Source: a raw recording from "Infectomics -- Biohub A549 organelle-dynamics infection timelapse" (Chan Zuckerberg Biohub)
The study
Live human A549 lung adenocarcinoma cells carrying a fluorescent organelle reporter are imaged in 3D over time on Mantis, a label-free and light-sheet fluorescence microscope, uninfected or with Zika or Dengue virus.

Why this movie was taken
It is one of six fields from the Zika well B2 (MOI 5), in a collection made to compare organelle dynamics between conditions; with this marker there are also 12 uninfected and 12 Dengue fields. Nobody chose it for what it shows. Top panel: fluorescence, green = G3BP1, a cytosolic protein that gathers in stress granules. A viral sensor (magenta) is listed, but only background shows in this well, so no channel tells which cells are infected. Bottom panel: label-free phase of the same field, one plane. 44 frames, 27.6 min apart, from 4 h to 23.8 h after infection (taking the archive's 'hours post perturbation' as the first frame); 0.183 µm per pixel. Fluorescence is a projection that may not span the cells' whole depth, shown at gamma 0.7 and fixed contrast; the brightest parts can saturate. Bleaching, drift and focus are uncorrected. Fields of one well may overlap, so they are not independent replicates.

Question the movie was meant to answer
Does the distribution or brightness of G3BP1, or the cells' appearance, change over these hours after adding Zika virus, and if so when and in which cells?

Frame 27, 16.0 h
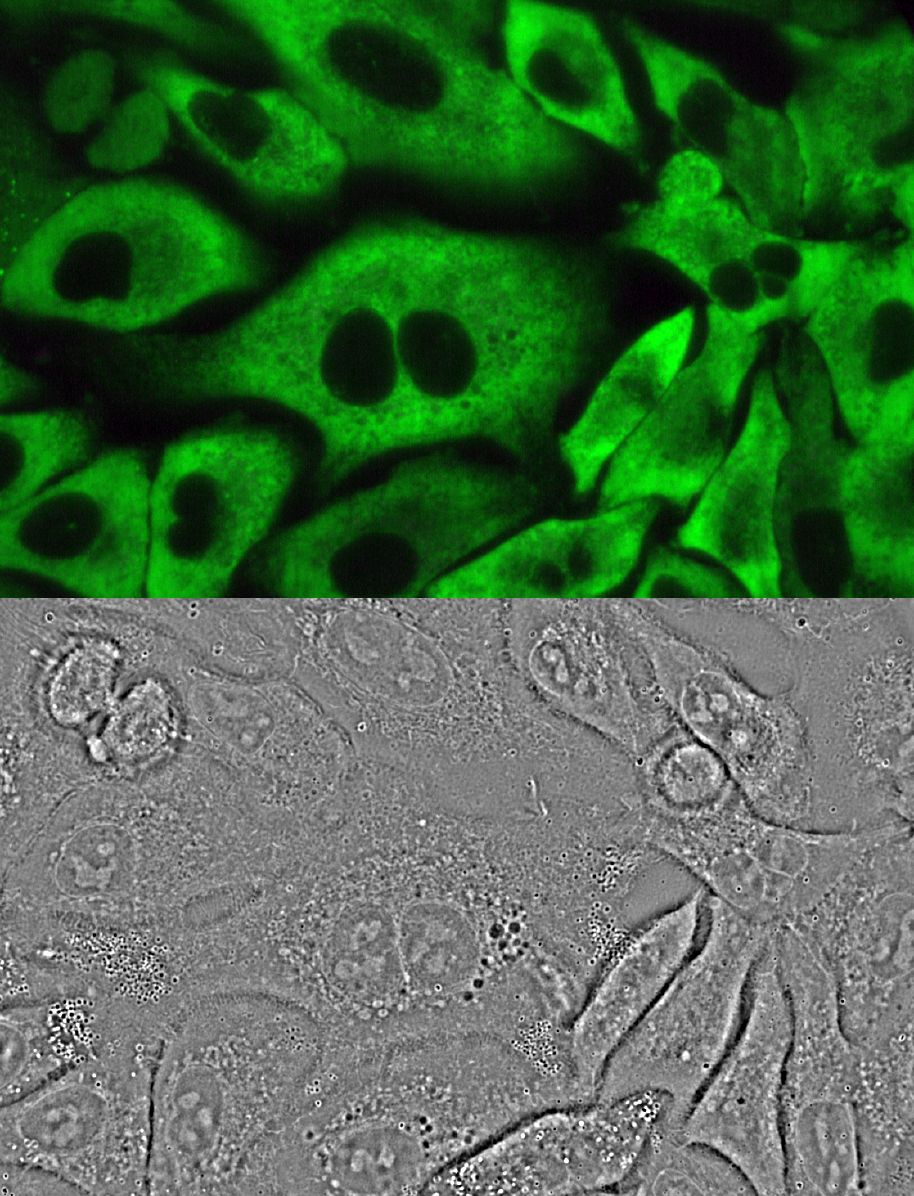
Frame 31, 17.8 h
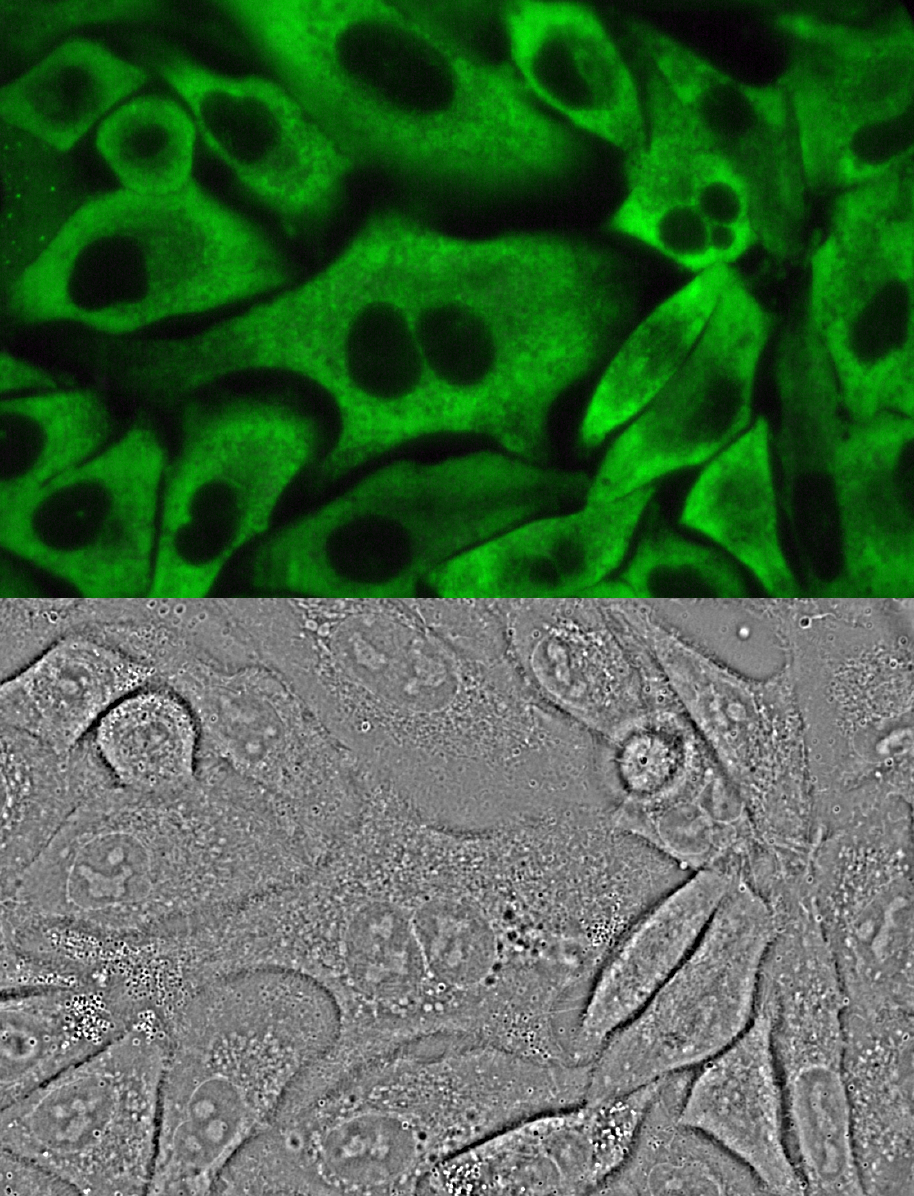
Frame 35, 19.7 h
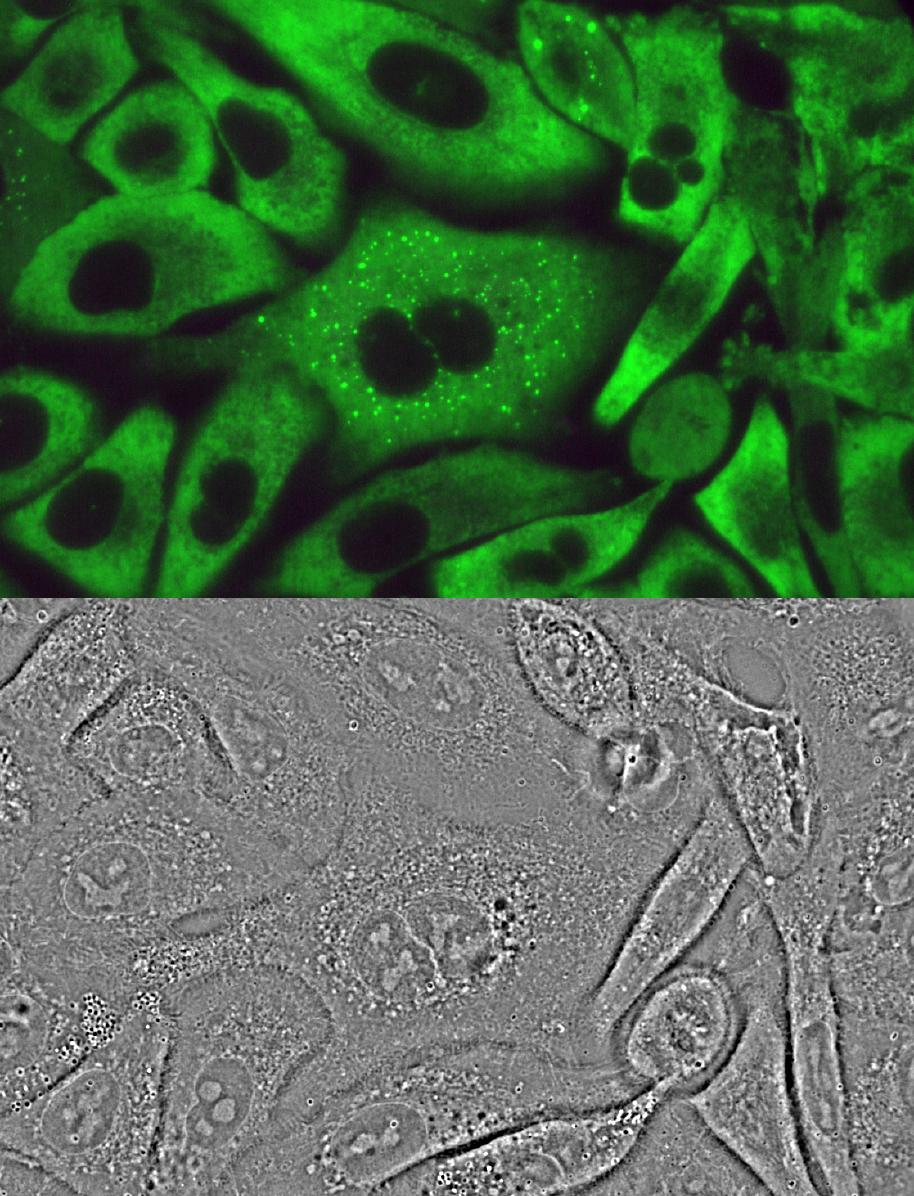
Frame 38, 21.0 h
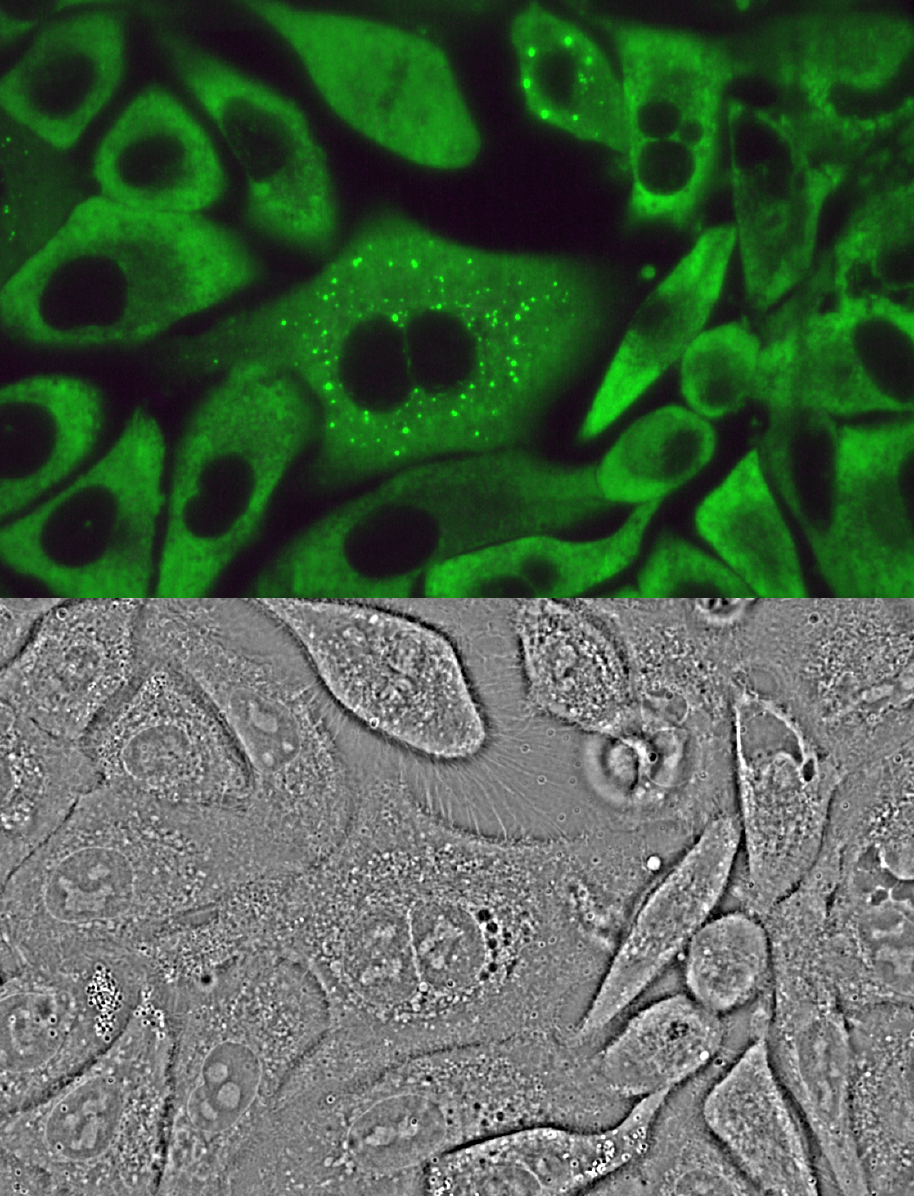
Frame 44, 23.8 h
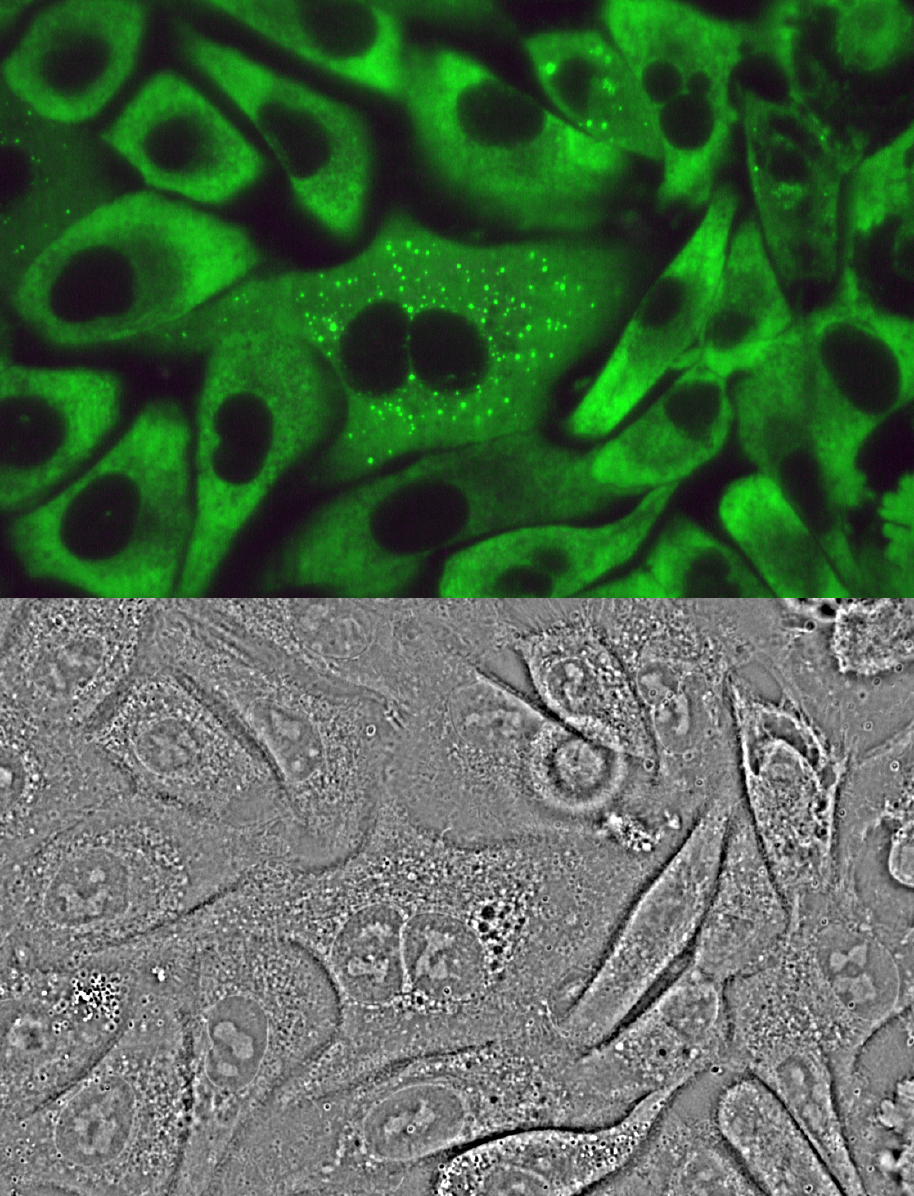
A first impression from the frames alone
A whole cell switches from smooth G3BP1 to many granules within one half-hour interval, then holds them for over four hours. Seen: the cytosol is smooth at 18.7 h. At 19.2 h tiny puncta already surround both nuclei, and by 19.7–20.1 h they are brighter and coarser. They persist to 23.8 h without clearing, mostly around the nuclei and over the side holding the vacuole cluster, and largely spare the thin outer lamella. Neighbours in contact stay smooth. Known: Zika is reported to restrain stress-granule assembly, so an abrupt, lasting response is not the simplest expectation in an infected cell; other RNA viruses can cause cycles of assembly and disassembly. Inference: the cell crossed a cell-wide threshold, such as PKR activation and eIF2α phosphorylation, and did not return. It may be infected with failed suppression, or an uninfected bystander under stress. The 28 min interval could miss short cycles.

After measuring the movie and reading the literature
Sudden, lasting G3BP1 granules in one cell
In a well given Zika virus, one large two-nucleus lung cell went from smooth to dozens of small G3BP1 granules between two consecutive images about 19 hours after infection and kept them for the remaining 4.6 hours; whether that cell was infected, and what kind of granule it made, was not tested.

What is seen concerns one cell. In the large binucleate cell of this Zika-well field, G3BP1 is diffuse to 18.7 h and granular from 19.2 h. Strong spots number 0-3 per frame through frame 33, 56 in frame 34 and 60-79 after that, in 11 of 11 remaining frames (4.6 h). Number is near plateau at once; spot area and contrast then grow, though median width hardly changes. Three neighbouring regions stay smooth.

Could the projection have made this? Frame 33 is off-plane and brighter across the field, and the projection may omit part of the cell's depth. Granules outside the projected depth before frame 34 cannot be wholly excluded, but frame 32 is in focus and smooth, and the upper-right cell's granules are sharp in frame 33. The safe bound on the switch is 55 min. Averaging or display cannot create spots in one cell beside smooth neighbours.

It is not unique. About 3 of roughly 20 cells here, about 5 in a second Zika field, 1-2 in a third and about 8 in a dengue field carry granules, against one rounded cell in two uninfected fields (counts by eye). This favours a virus-triggered response, but it is one well per condition, fields may overlap, and spot counts do not independently support the third Zika field.

Several results go against a simple story. Two cells here and one in another Zika field start at frames 33-34, so a well-wide disturbance is possible. A dengue-well cell faded and re-formed its granules before blebbing apart, while another dengue cell kept its granules. In the third Zika field a cell's spots at frame 28 are absent at frame 34. I therefore claim no difference between the viruses, and no rule that Zika granules last.

The cause is untested. PKR and eIF2alpha phosphorylation fits the timing in infected A549. RNase L-dependent bodies fit about as well: A549 forms these small, round, G3BP1-positive foci after dsRNA without PKR. Composition stains, ISRIB or knockouts would decide; no channel here shows infection or granule type.

Zika usually limits stress granules, with 0% in unstressed infected Vero cells but about 10% in infected Huh7, so a granular minority is not surprising. The nearest opened paper, PMC7008361, already filmed such foci in A549 after transfected dsRNA. What remains new is a single live record of abrupt, lasting assembly in a Zika-exposed cell: a new case of a known kind.

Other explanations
1. RNase L-dependent body versus stress granule (33% against 37%, both inside the 70%). For RLBs: in A549, dsRNA gives mainly small, spherical G3BP1 foci independent of p-eIF2alpha (PMC7008361); RNase L is active in most dengue-infected A549 (PMC8177694). Against: width is near the resolution limit, and one dengue-well cell faded and re-formed granules, as stress granules can. G3BP1 alone cannot decide.
2. Ordinary or well-wide stress (light, temperature, crowding, binucleate state), about 17%. For: upper-right cell at frame 33, the named cell at 34 and a cell of another Zika field at 34, close to a brightness and focus shift at frame 33; one control cell granulates. Against: most cells stay smooth, left-edge and other cells start earlier, and control binucleate and multilobed cells stay smooth in the frames viewed.
3. Uninfected bystander with paracrine granules, about 12%. For: such granules form in 10-20 min, also in A549 (PMC8976915). Against: shown for calicivirus, disassemble faster than stress granules, neighbours not recruited.
4. Focus or projection artefact, about 1%. Against: 11 consecutive positive frames, smooth neighbours beside it in the same images.

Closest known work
Nearest, opened: PMC7008361 (passages). Same: A549, GFP-G3BP1, live imaging, small foci after dsRNA, with per-cell timing of stress granules in RNase L knockouts. Differs: transfected poly(I:C), not virus. Left as new: one live record of abrupt onset and 4.6 h persistence in a Zika-exposed cell.
Others opened in passages: PMC6613768: Zika MOI 5, 24 h, about 10% of Huh7 cells with TIA-1 granules; fixed cells. PMC10653888: PKR-dependent p-eIF2alpha in Zika/DENV4-infected A549 after 12 h; no granule imaging in passages read. PMC5531678: 0% granules in unstressed Zika-infected Vero. PMC12472450 (review): describes Ruggieri 2012 live, oscillating granules in infected IFN-treated cells; the original was not opened. PMC8177694: RNase L active in dengue-infected A549. PMC8976915: paracrine granules, calicivirus.

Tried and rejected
Low-threshold whole-field counts did not separate granules from texture, edges and debris; even at 0.28 only the main and dengue fields clearly rose. At 0.45 the main field goes from 33 to 92 at frame 34. Zika B_2_002001 rises modestly (17-35 late against 4-18 before). Zika B_2_000001 does not rise late (8-25, against 4-19 at the start) but has an uninspected transient of 18-40 in frames 22-25, so its repeat rests on the eye alone. Frame-33 defocus as the cause was rejected but loosens the onset bound to 55 min. A Zika-sustained/dengue-cycling contrast was considered and dropped on the counts. Literature searches found no live Zika granule time course; weak evidence. A check gave no output and is unused.

